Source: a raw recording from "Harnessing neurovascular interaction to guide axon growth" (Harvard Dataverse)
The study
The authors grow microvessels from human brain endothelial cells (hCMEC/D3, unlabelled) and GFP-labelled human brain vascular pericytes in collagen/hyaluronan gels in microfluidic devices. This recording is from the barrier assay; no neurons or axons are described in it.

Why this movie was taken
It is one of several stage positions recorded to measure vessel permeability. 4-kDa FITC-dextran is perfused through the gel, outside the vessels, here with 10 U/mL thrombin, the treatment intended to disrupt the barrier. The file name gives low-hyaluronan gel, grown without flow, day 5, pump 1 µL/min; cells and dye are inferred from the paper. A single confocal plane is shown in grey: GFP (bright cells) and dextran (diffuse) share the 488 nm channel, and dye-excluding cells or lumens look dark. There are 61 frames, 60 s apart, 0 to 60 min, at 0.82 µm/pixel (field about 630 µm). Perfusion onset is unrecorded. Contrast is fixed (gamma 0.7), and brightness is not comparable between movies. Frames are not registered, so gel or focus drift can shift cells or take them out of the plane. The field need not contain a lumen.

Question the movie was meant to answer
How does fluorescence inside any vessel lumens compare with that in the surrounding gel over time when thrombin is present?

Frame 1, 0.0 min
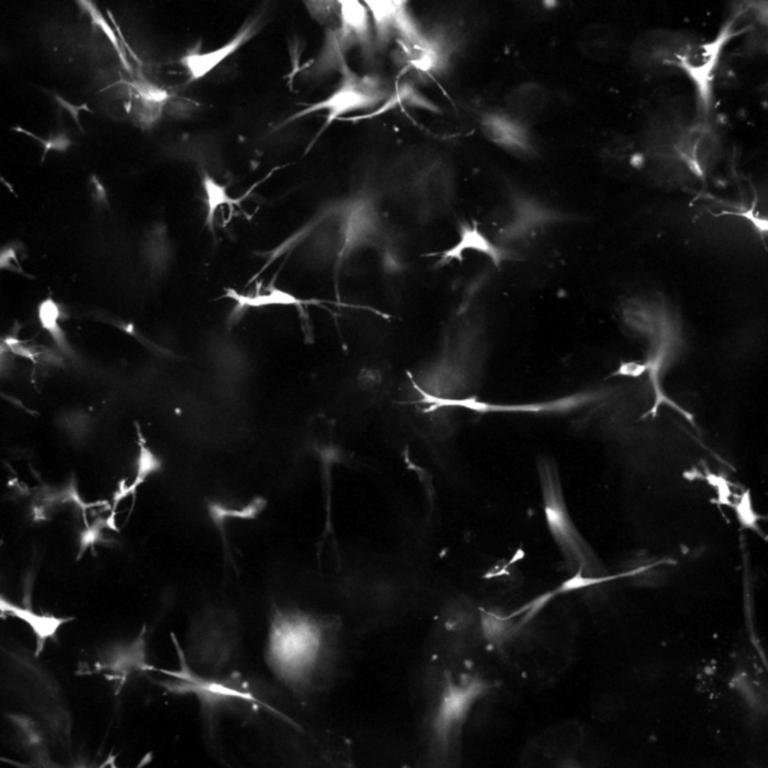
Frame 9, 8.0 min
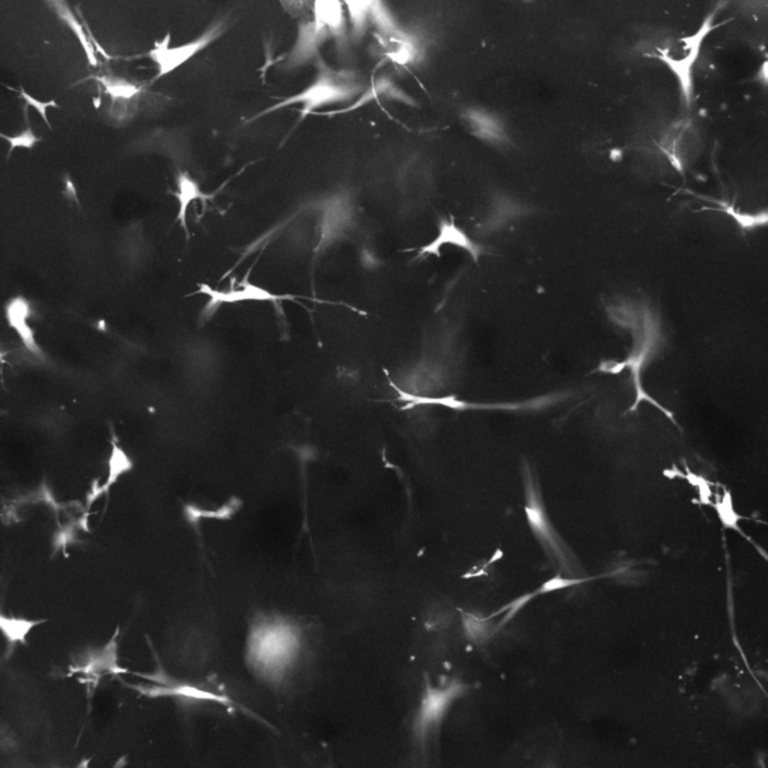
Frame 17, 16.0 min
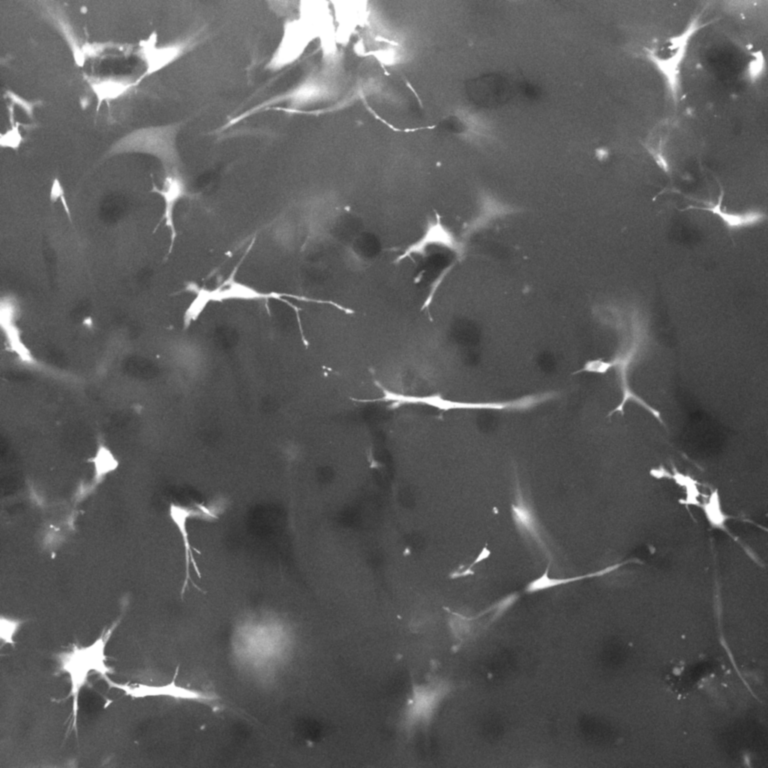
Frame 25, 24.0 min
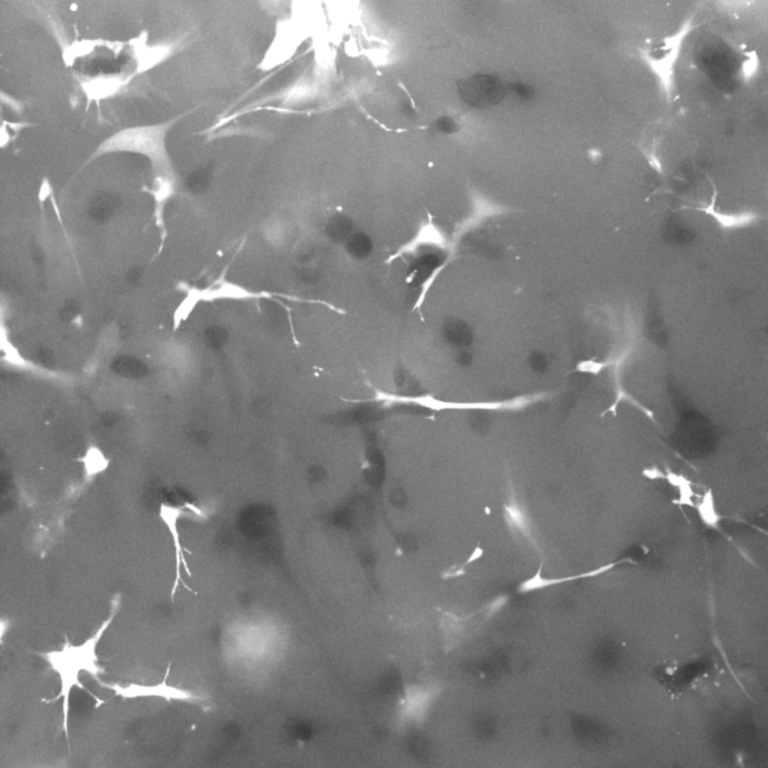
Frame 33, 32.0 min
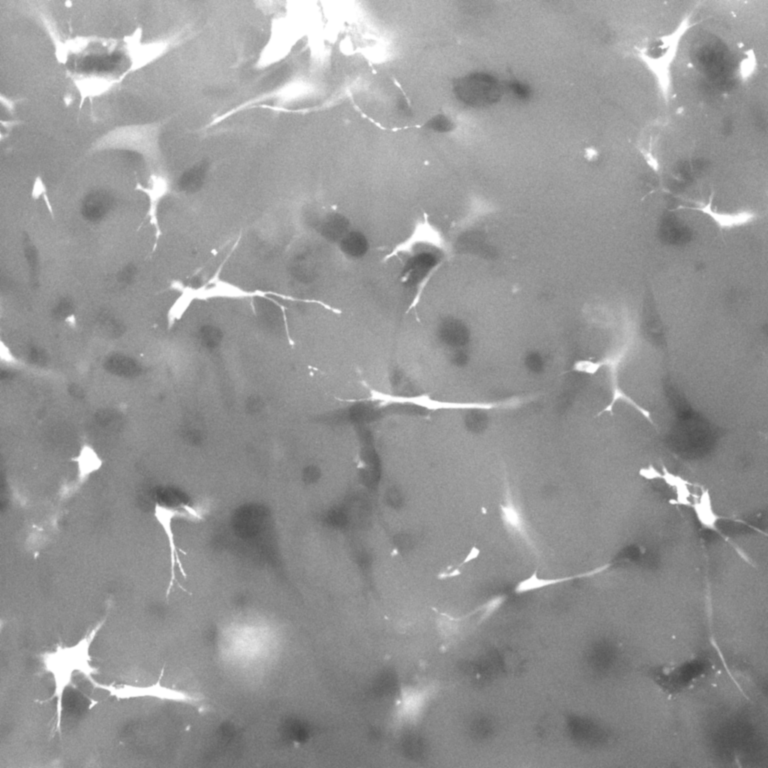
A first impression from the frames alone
Unlabelled cell appears to carry bright puncta that were there before the dye. Seen: a cluster of small bright specks is present at 0-5 min, before or just as dextran arrives. Once the gel lights up (about 13-30 min), a dye-excluding cell is exposed at the same place with the specks on or in it. Puncta that predate the dye cannot be endocytosed dextran. Inference: an unlabelled, probably endothelial, cell may hold GFP-bearing pericyte fragments or vesicles, through efferocytosis or direct transfer. Autofluorescent lysosomes, a dying pericyte or debris lying on the cell are real alternatives. The notes do not explain this cell.

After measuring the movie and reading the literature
Bright specks on one dark cell before dye
In one of 56 dark objects counted in this movie, a cluster of small glowing specks was already present before the dye arrived and stayed with the cell for half an hour, but the movie cannot show whether the specks are inside it, on its surface, or what they are made of.

The tests that would decide this finding cannot be run: there is no z-stack, spectral separation, cell-type marker or gel without GFP cells. The test that could be run for "inside the cell" came out against it.

What is seen is one cell, 1 of 56 dark objects in this movie, carrying a cluster of bright specks. Local gel signal is flat for frames 1-3 and the specks are plain in frames 1 and 2, so they are not swallowed dextran. After correcting about 39 px of local drift, they map onto the outline that the dye later reveals. Relative positions change by at most about 1.2 um over 29 minutes.

Whether they are "in" the cell is less clear. Because bright specks distort a darkness outline, I painted them out and redrew it. Then 3-6 of 21 specks lie inside, which is chance. Ten of 21 lie within about 3 um of the edge, twice the expected number (p=0.012-0.044), but turning the pattern in place gives p=0.10-0.15. My earlier, stronger figure (p=0.005) was inflated. Focus drift shows specks at more than one depth, and they have largely left the plane by frame 61 while the cell remains. Pre-dye signal within the outline is raised (12-24 against 2-4 in gel). That could be weak GFP, specks at other depths, or blur from the GFP structure beside it. A single optical section could itself superimpose specks from another depth; smoothing and gamma could widen or merge them but not create the cluster.

I therefore lean, at about 40%, towards shed or beaded pericyte material stuck on or near this cell. A pericyte process runs alongside, and beaded processes and a loose clump without a dark cell occur in the same field. Uptake or transfer, a dying or faint pericyte, autofluorescent granules and overlay remain possible. Cause and mechanism are untested, and nothing here applies beyond this one cell.

It does not repeat in three testable thrombin fields (95 dark objects). The one automatic hit, in field09, is a pericyte-bounded space rather than a speckled cell, and field04 gives only weak candidates. Two no-thrombin fields start with dye present and cannot test it.

The source paper, in the passages searched, uses the assay only for permeability. The nearest opened paper reviews phagocytosis by brain endothelial cells, including this line; endothelial clearance of dead pericytes has been proposed in retina. What remains new is a single ambiguous cell.

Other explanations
1. Inside an unlabelled endothelial cell after engulfment or transfer: about 20%. For: 3-6 specks over the cell, all specks stay with it, raised pre-dye signal inside. Against: inside count is at chance; no uptake or trafficking seen; recipient cell type unknown.
2. The dark cell is a dying or weakly labelled pericyte with GFP left in blebs or granules: about 20%. For: pre-dye signal inside (24 lobe, 12 body, 2-4 gel). Against: blur from specks and the GFP neighbour is not separated; the body looks dark against the dye by frames 6-10.
3. Autofluorescent lysosomes or lipofuscin in the dark cell: about 12%. For: granular, before dye, one 488 nm channel. Against: many specks outside the outline; no similar cluster in 55 other dark objects.
4. Overlay of debris at another depth: about 8%. For: inside count at chance, rotation-only rim test not significant, 7.6 compact specks per 10,000 um2 in the field. Against: densest compact-speck cluster in the field (12 in a disc whose 99th percentile is 7) and rigid shared drift.
Endocytosed dextran is excluded for these specks unless dye reached the field before recording, of which there is no sign.

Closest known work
Nearest: PMC11959998 (opened, passages): review of brain endothelial cells as non-professional phagocytes, including hCMEC/D3 taking up aged red cells and mouse cells taking up myelin debris. Same: possible recipient line. Differs: cargo was not pericyte material in the passages returned, and internalisation was shown in 3D. Left as new: only one speckled dark cell beside GFP pericytes, with internalisation unproven.
PMC12428674 (opened, passages): retina review naming partner endothelial cells as possible clearers of dead pericytes. Same idea; differs: disease setting, proposal only.
PMC8070972 (opened, passages): no Cre transfer by vesicles between stromal and endothelial cells. Same: co-culture transfer question; differs: RNA reporter, negative, cannot measure uptake.
PMC11473597 (abstract only): migrasomes on retraction fibres; possible speck form, no such case in abstract.
PMC8973892 (abstract only): autofluorescent granules mislead microglia imaging; different cell.
PMC6296015 (abstract only): endothelial vesicle uptake in 3D; purified endothelial vesicles.

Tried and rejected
Endocytosed dextran: rejected, specks precede dye. Drift mismatch: rejected after registration. My first rim statistic: downgraded after painting out the specks. General speck enrichment in dark cells: not found in four fields; the measure did flag several target specks. Field09 object with 8 specks: rejected on viewing. Free trafficking: no relative motion above about 1.2 um in 29 min, though confined vesicles would look alike. Other dense clusters inspected: beaded processes or loose clumps. Raised pre-dye signal as proof of a GFP-positive cell: not accepted, blur not separated. Cannot be run here: z-stack, spectral unmixing, anti-GFP, cell-type marker, GFP-free gel.

